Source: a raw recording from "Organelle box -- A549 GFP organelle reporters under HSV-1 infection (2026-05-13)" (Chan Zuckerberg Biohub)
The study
Live A549 human lung adenocarcinoma cells, each well carrying one GFP-tagged organelle marker, were left uninfected or infected with mCherry-tagged herpes simplex virus 1 at MOI 3 and imaged on a spinning-disk confocal every 3 h.

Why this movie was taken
It is one uninfected control field (well D2) of the MAP4 set, which has 8 control fields and 16 infected fields (well C2), for comparison with infection. Four panels show the same field. Top left: GFP-tagged MAP4, a marker for microtubules (maximum projection, which may not span the cells' whole depth). Top right: label-free phase, one plane. Bottom left: the virus's mCherry channel, which would fill infected cells, one plane; no virus was added here. Bottom right: Hoechst (DNA), one plane. 8 frames, at 0, 3, 6, 9, 12, 15, 18 and 21 h after virus was added to the infected wells. 0.352 µm per pixel. Fluorescence is shown with gamma 0.7 and fixed contrast; the brightest parts can saturate. Bleaching, drift and focus are uncorrected. Cells can move, divide or detach unseen between frames. Fields of one well may overlap and are not independent replicates. The recording was not chosen for what it shows and may be uneventful.

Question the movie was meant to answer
Without virus, what happens over 21 h to the MAP4 signal, the nuclei, and the number, shape and arrangement of the cells, if anything?

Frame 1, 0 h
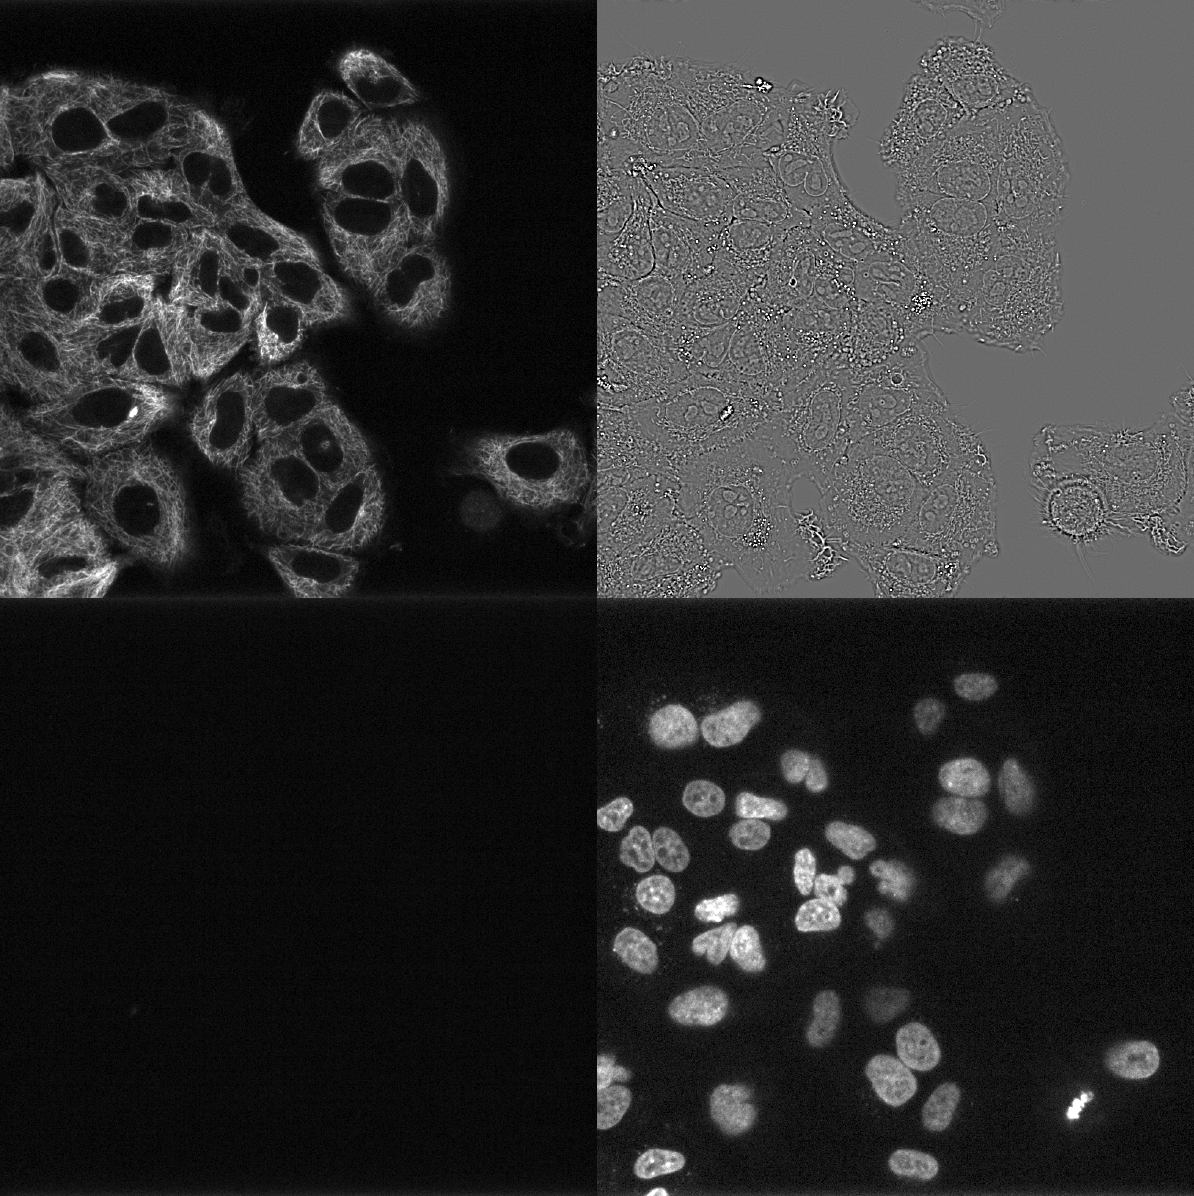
A549 cells are lung adenocarcinoma cells that grow as epithelial islands. Their microtubules organise the cytoplasm, carry organelles and, at division, are rebuilt into a spindle. MAP4 binds along the microtubule lattice and stabilises it, so GFP-MAP4 reports the network. HSV-1 capsids are known to ride microtubules to the nucleus, probably with dynein [PMC5850399], and infection can later rearrange them. This virus-free well shows what growth and time alone do.

The cells are now healthy and proliferating. About 40 nuclei lie in a cohesive sheet and neighbouring islands, with free substrate for spreading. MAP4 makes the sheet and the upper island look separate, but phase shows thin lamellae already joining them along much of the cleft, beneath or too thin for this projection. Interphase cells carry dense MAP4 filaments that wrap the nucleus and reach the periphery, while the nuclei exclude the marker. MAP4 level varies between cells, probably through uneven expression and thickness. Several nuclei are lobed or notched, and one has a small round body beside it, irregularities common in cancer lines.

Near the isolated cell to the right, one cell has rounded up with its chromosomes condensed in a bar, consistent with metaphase seen edge-on. Its MAP4 is faint and no spindle is resolved, perhaps because it expresses little, holds MAP4 in a soluble form, or rises above the projected depth.

The mCherry channel is essentially empty, as expected. Its one faint speck coincides with a compact MAP4-bright, phase-dense body, probably autofluorescent material rather than microtubules or virus.

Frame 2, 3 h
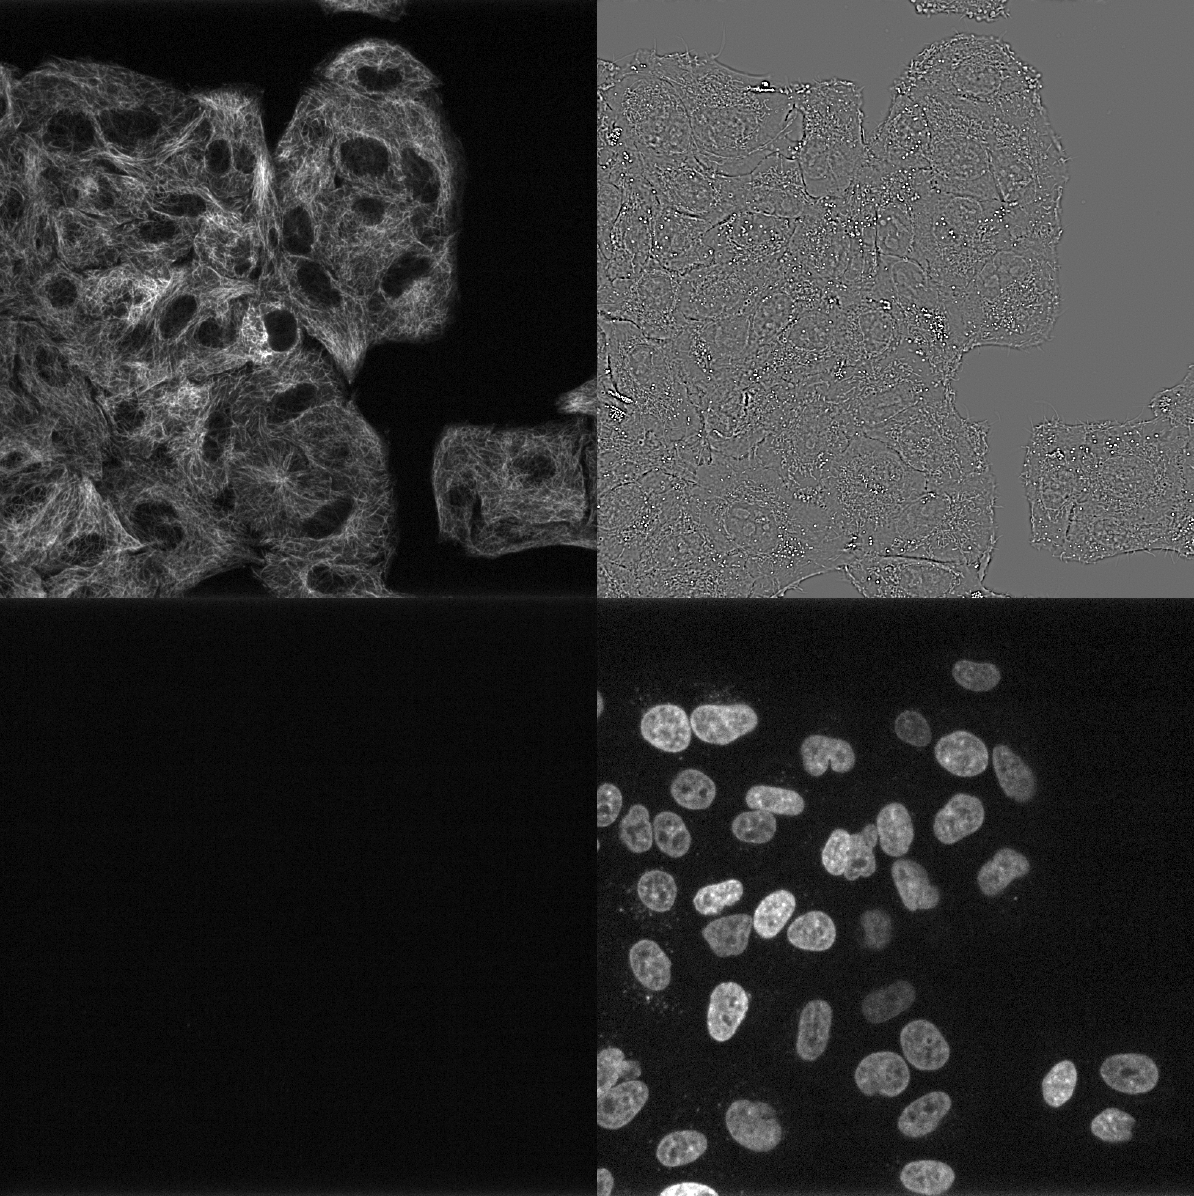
The cells are dividing and spreading. Beside the isolated cell, the metaphase cell has gone; its former site now holds two smaller nuclei near the original one, almost certainly its daughters. So it probably completed mitosis within 3 h, and both daughters have flattened and rebuilt interphase MAP4 networks. That makes low expression a poor explanation for the faint mitotic signal; rounding above the projected depth or release of MAP4 from microtubules during mitosis fits better.

The main sheet and the upper island are knitting together: several nuclei shift by roughly 10–15 µm toward the island, and long MAP4 bundles run along the junction. Phase confirms that the open pocket at the top of the cleft shortens and that a small gap lower in the sheet fills, probably by lamellar spreading rather than new cells. The real advance is smaller than MAP4 suggests, because thin lamellae already crossed much of the cleft at 0 h: cells go from about 66% to 73% of the field in phase, and the island's outer margin barely moves.

MAP4 filaments now cross the nuclear shadows and one cell shows a radial array, probably centred on its centrosome; a deeper projection nearer the substrate probably explains the filled shadows without network remodelling. No mCherry-filled cells appear.

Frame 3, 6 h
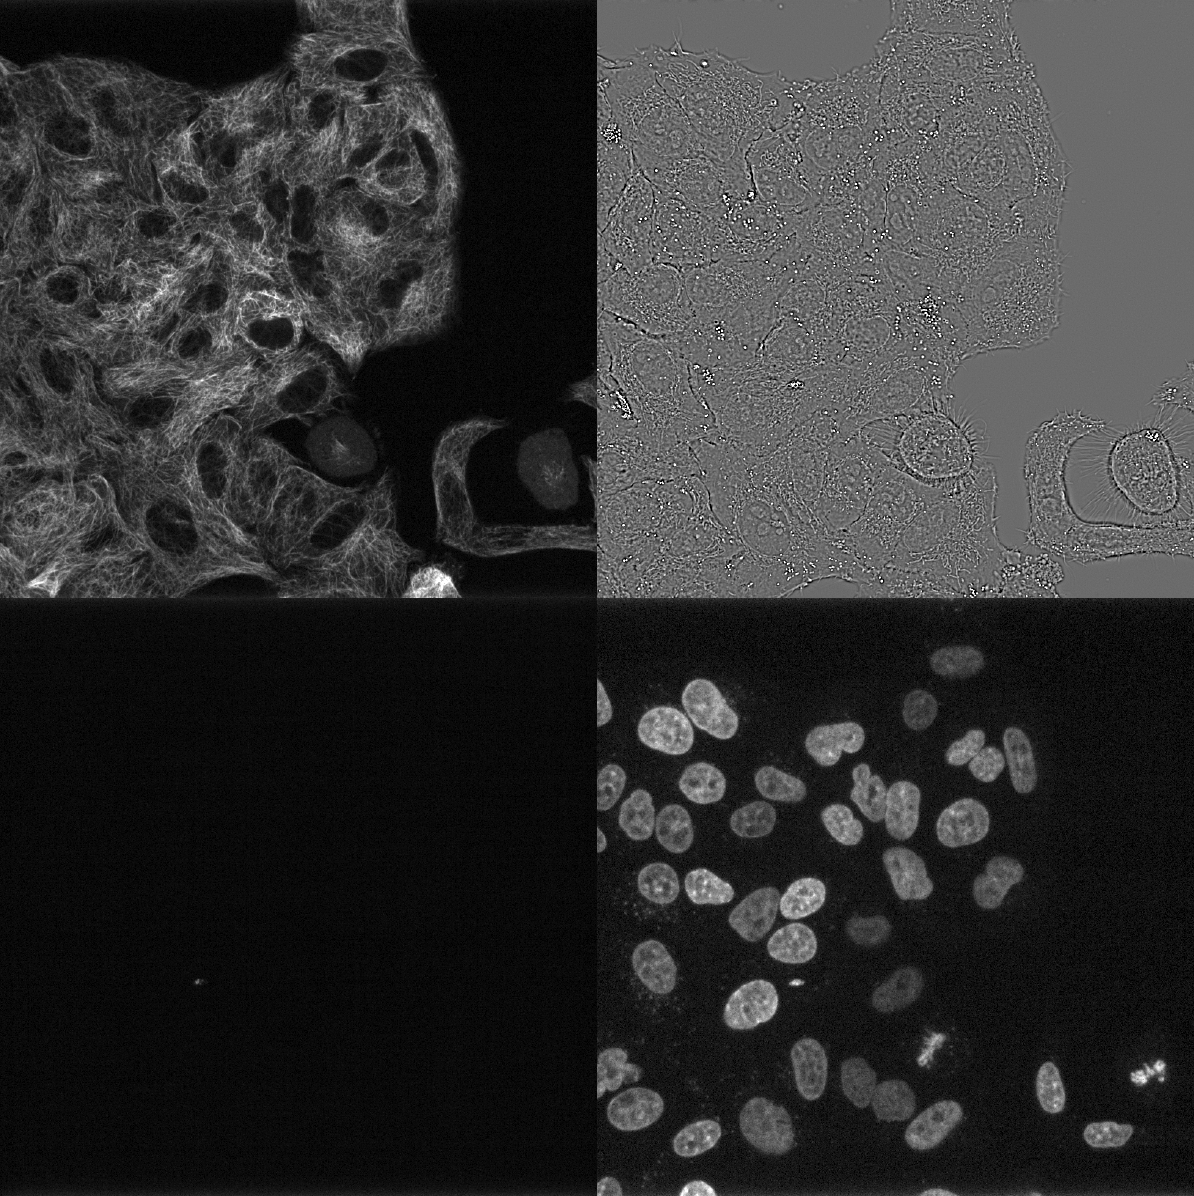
Division now dominates. One cell at the sheet's edge and one in the isolated group have rounded up with condensed chromosomes, the first in a metaphase-like plate and the second in a clumpier bar. Retraction fibres anchor both to their former footprints. The second cell's neighbours, the probable daughters from 3 h, bend around it as a crescent.

In both mitotic cells the interphase filaments are gone and MAP4 is mostly dim and diffuse, but each keeps a brighter cluster of short filaments at the chromosomes, most spindle-like in the edge cell. So some MAP4 stays on spindle microtubules while much of it is off the lattice. Mitotic phosphorylation of MAP4, with Cdk1–cyclin B an important kinase, is known to weaken its microtubule binding [PMC7479186], so a soluble pool probably contributes alongside the cells' height.

Two more divisions probably finished unseen: a nucleus in the upper island and the one beneath the radial array are each replaced by a smaller pair. That array may have marked a centrosome maturing before mitosis.

The cleft has closed into one sheet. A bright mCherry speck also fluoresces with Hoechst and is phase-dense, suggesting autofluorescent debris rather than infection.

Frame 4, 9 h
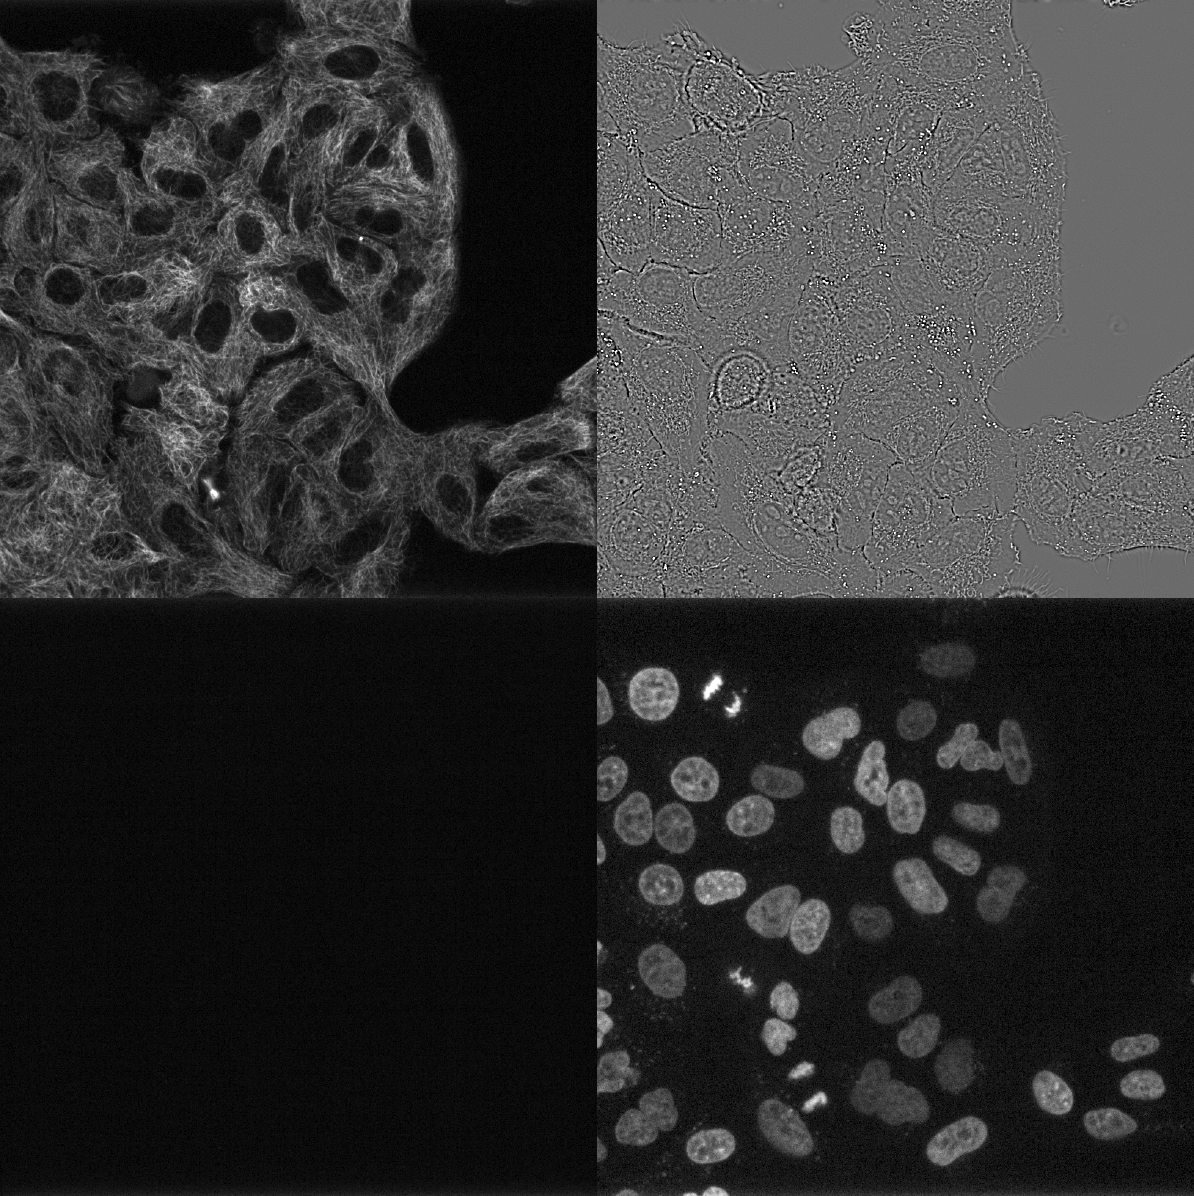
The cells are still cycling, and three are now in mitosis at different stages. One, at the sheet's left, has irregular condensed chromosomes and dim, diffuse MAP4, consistent with prometaphase or metaphase. Another, at the upper edge, is in anaphase, with two chromatid sets about 10 µm apart and MAP4 fibres running between and beyond them, so its spindle carries the marker. A third, low in the sheet, is further along: its sets are about 12 µm apart in two cell bodies already parted by a furrow, with an intense MAP4 body between them, probably the compacted central spindle or early midbody. As Cdk1 activity falls after anaphase onset, MAP4 is expected to regain microtubule binding, although bundling alone would also brighten the midzone.

Both cells in mitosis at 6 h probably finished: the isolated group now has four nuclei, and new nuclei lie near the edge cell's site. In the upper island a large nucleus is replaced by a pair with a MAP4 dot between them, probably a midbody. Another small pair carries curled, bright MAP4 filaments, perhaps daughters not yet fully spread.

The isolated cells have flattened and joined the sheet. The speck is not visible, which fits loose debris or a change of plane.

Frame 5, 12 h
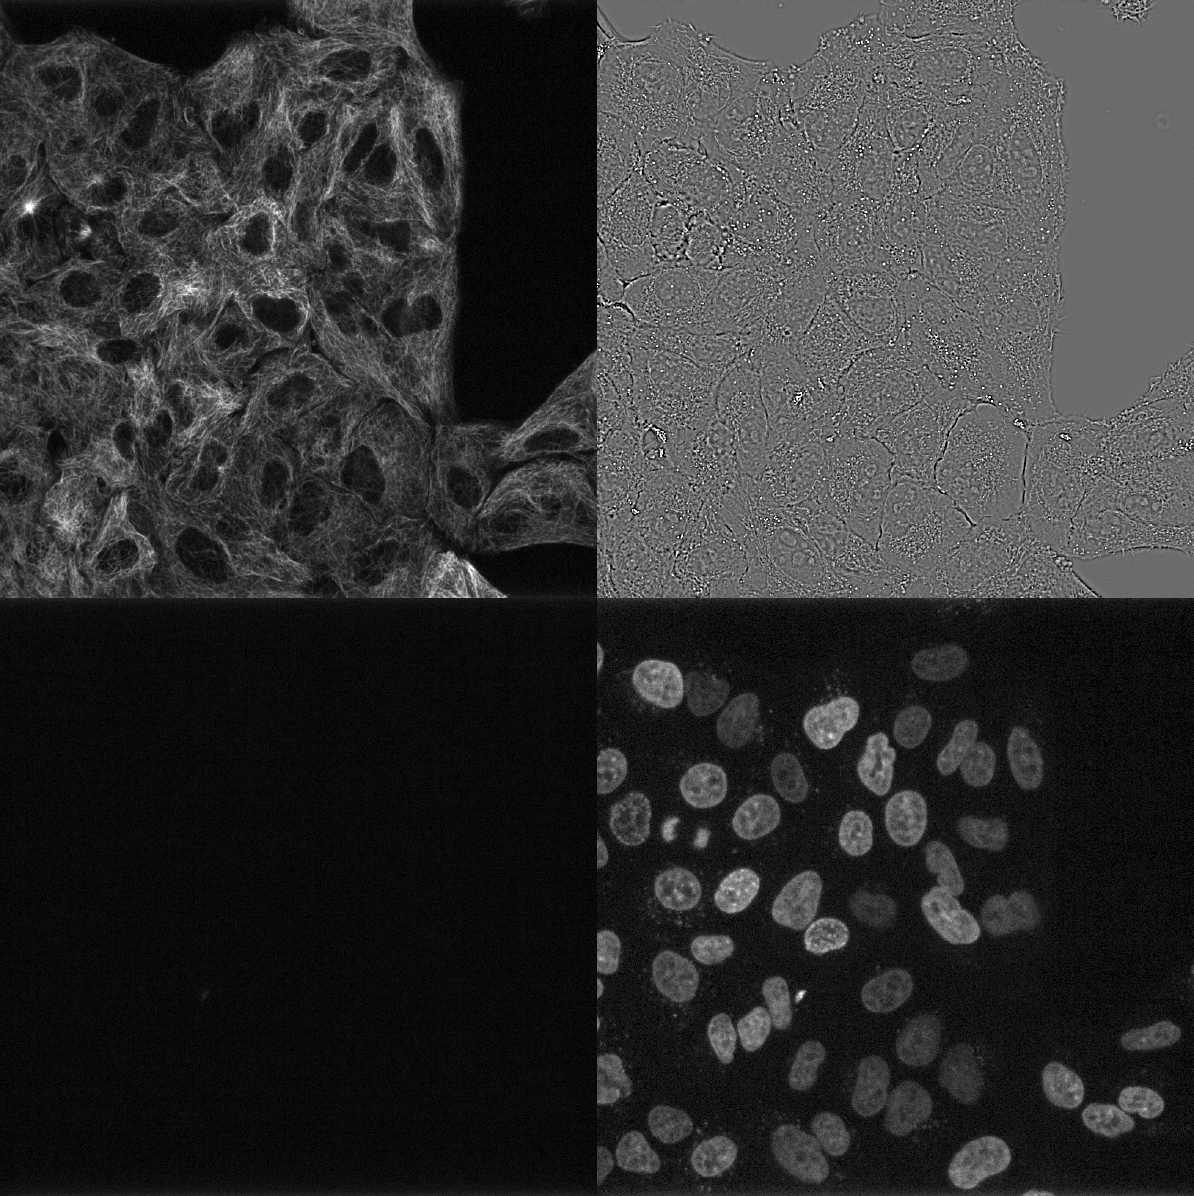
The sheet is still dividing and spreading. Last frame's mitoses have probably all finished: two flattened interphase nuclei lie at the upper-edge anaphase site, another pair flanks the lower late-anaphase site, and extra nuclei surround the prometaphase site, though individual parentage there is uncertain.

At the left of the sheet, one of two neighbouring nuclei has become two compact chromatid sets about 12 µm apart inside paired rounded cell bodies, consistent with telophase. A MAP4 fan lies between the sets, against the inner face of one, where central-spindle or newly regrowing microtubules would be expected. Beside it, the other nucleus has coarse, clumped chromatin and a star-shaped MAP4 aster at its rim. This suggests prophase, when centrosomes are known to mature and nucleate more microtubules, and makes my 6 h reading of the radial array more plausible.

The outer margin advances about 20 µm into the notch beside the formerly isolated group, probably by lamellar spreading. Two clustered nuclear outlines resolve into separate pairs, so some apparent lobing was probably overlap. A faint mCherry speck again matches a Hoechst-bright, phase-dense body, so such debris persists or recurs; no cell fills with mCherry.

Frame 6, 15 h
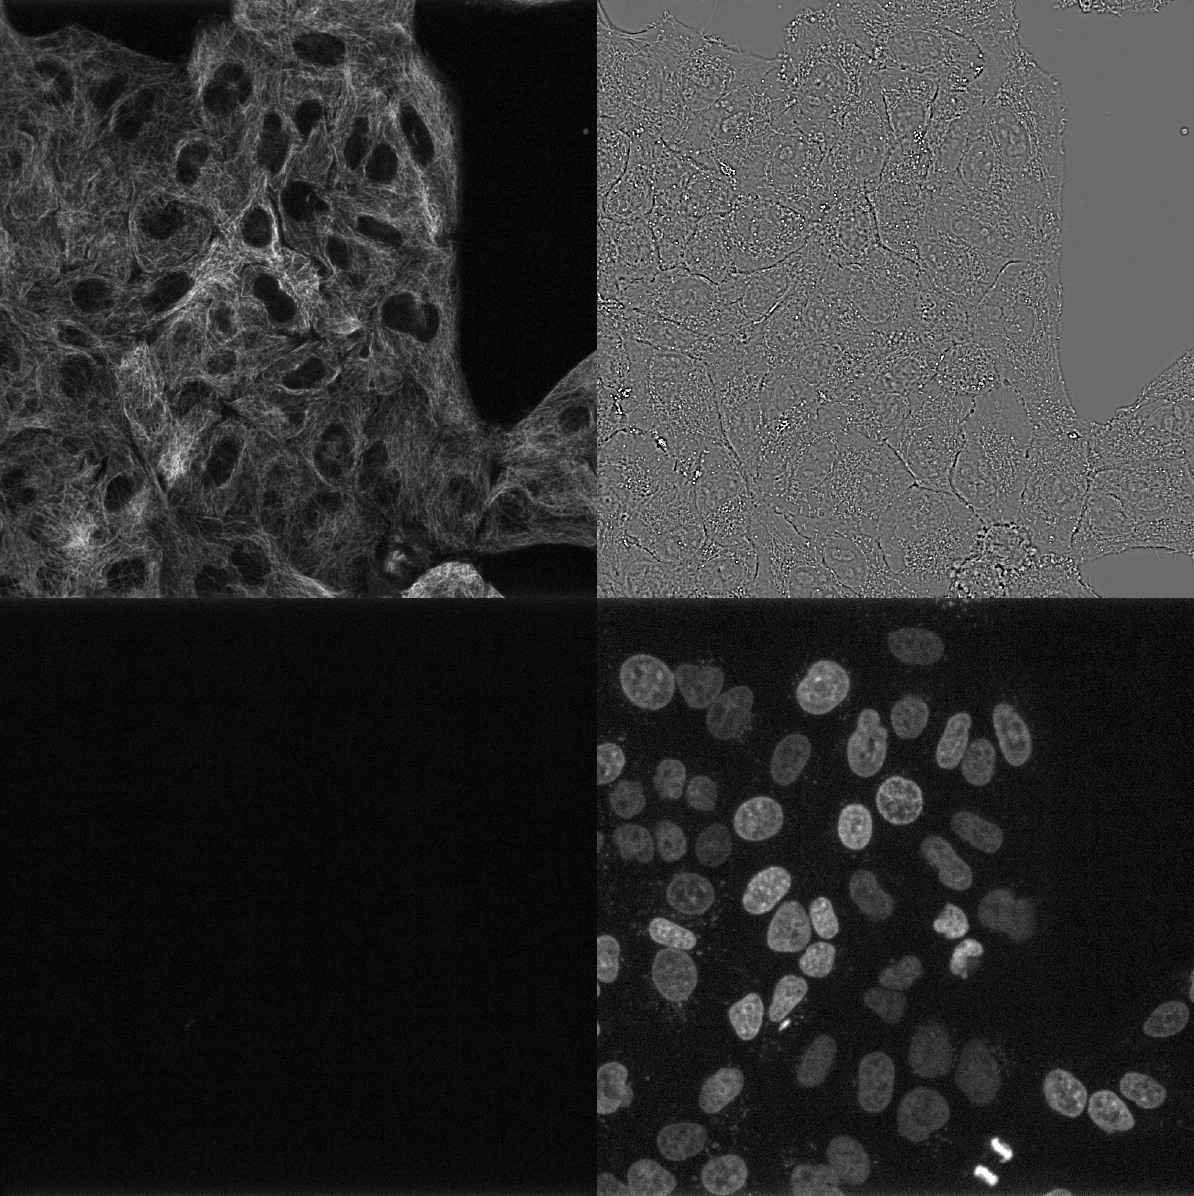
The sheet is still dividing briskly, with divisions at several stages. At its left, last frame's telophase pair and the neighbouring coarse-chromatin nucleus have given way to a cluster of small, decondensed nuclei, consistent with both divisions finishing; this supports the prophase reading of that MAP4 aster. In the middle of the sheet, two single nuclei are each replaced by a smaller pair. Another large nucleus has become two compact, irregular ones, probably just past telophase; MAP4 filaments already surround them and no rounded cell bodies remain in phase, so these daughters seem to have respread quickly.

At the lower margin, a cell is in late anaphase: its chromatid sets are about 10 µm apart, its surface blebs and furrows, and its otherwise dim MAP4 brightens between the sets, consistent with the central spindle. This repeats the midzone enrichment seen at 9 h. One round nucleus with coarse chromatin may be approaching mitosis.

Nuclei have risen from about 40 at 0 h to nearly five dozen, an apparent doubling time near 25 h, close to the 23.6 h reported for untreated A549 [PMC7781920], though migration also contributes. The margin has filled the right-hand notch further, by about 10 µm. The mCherry/Hoechst speck persists, and no cell fills with mCherry.

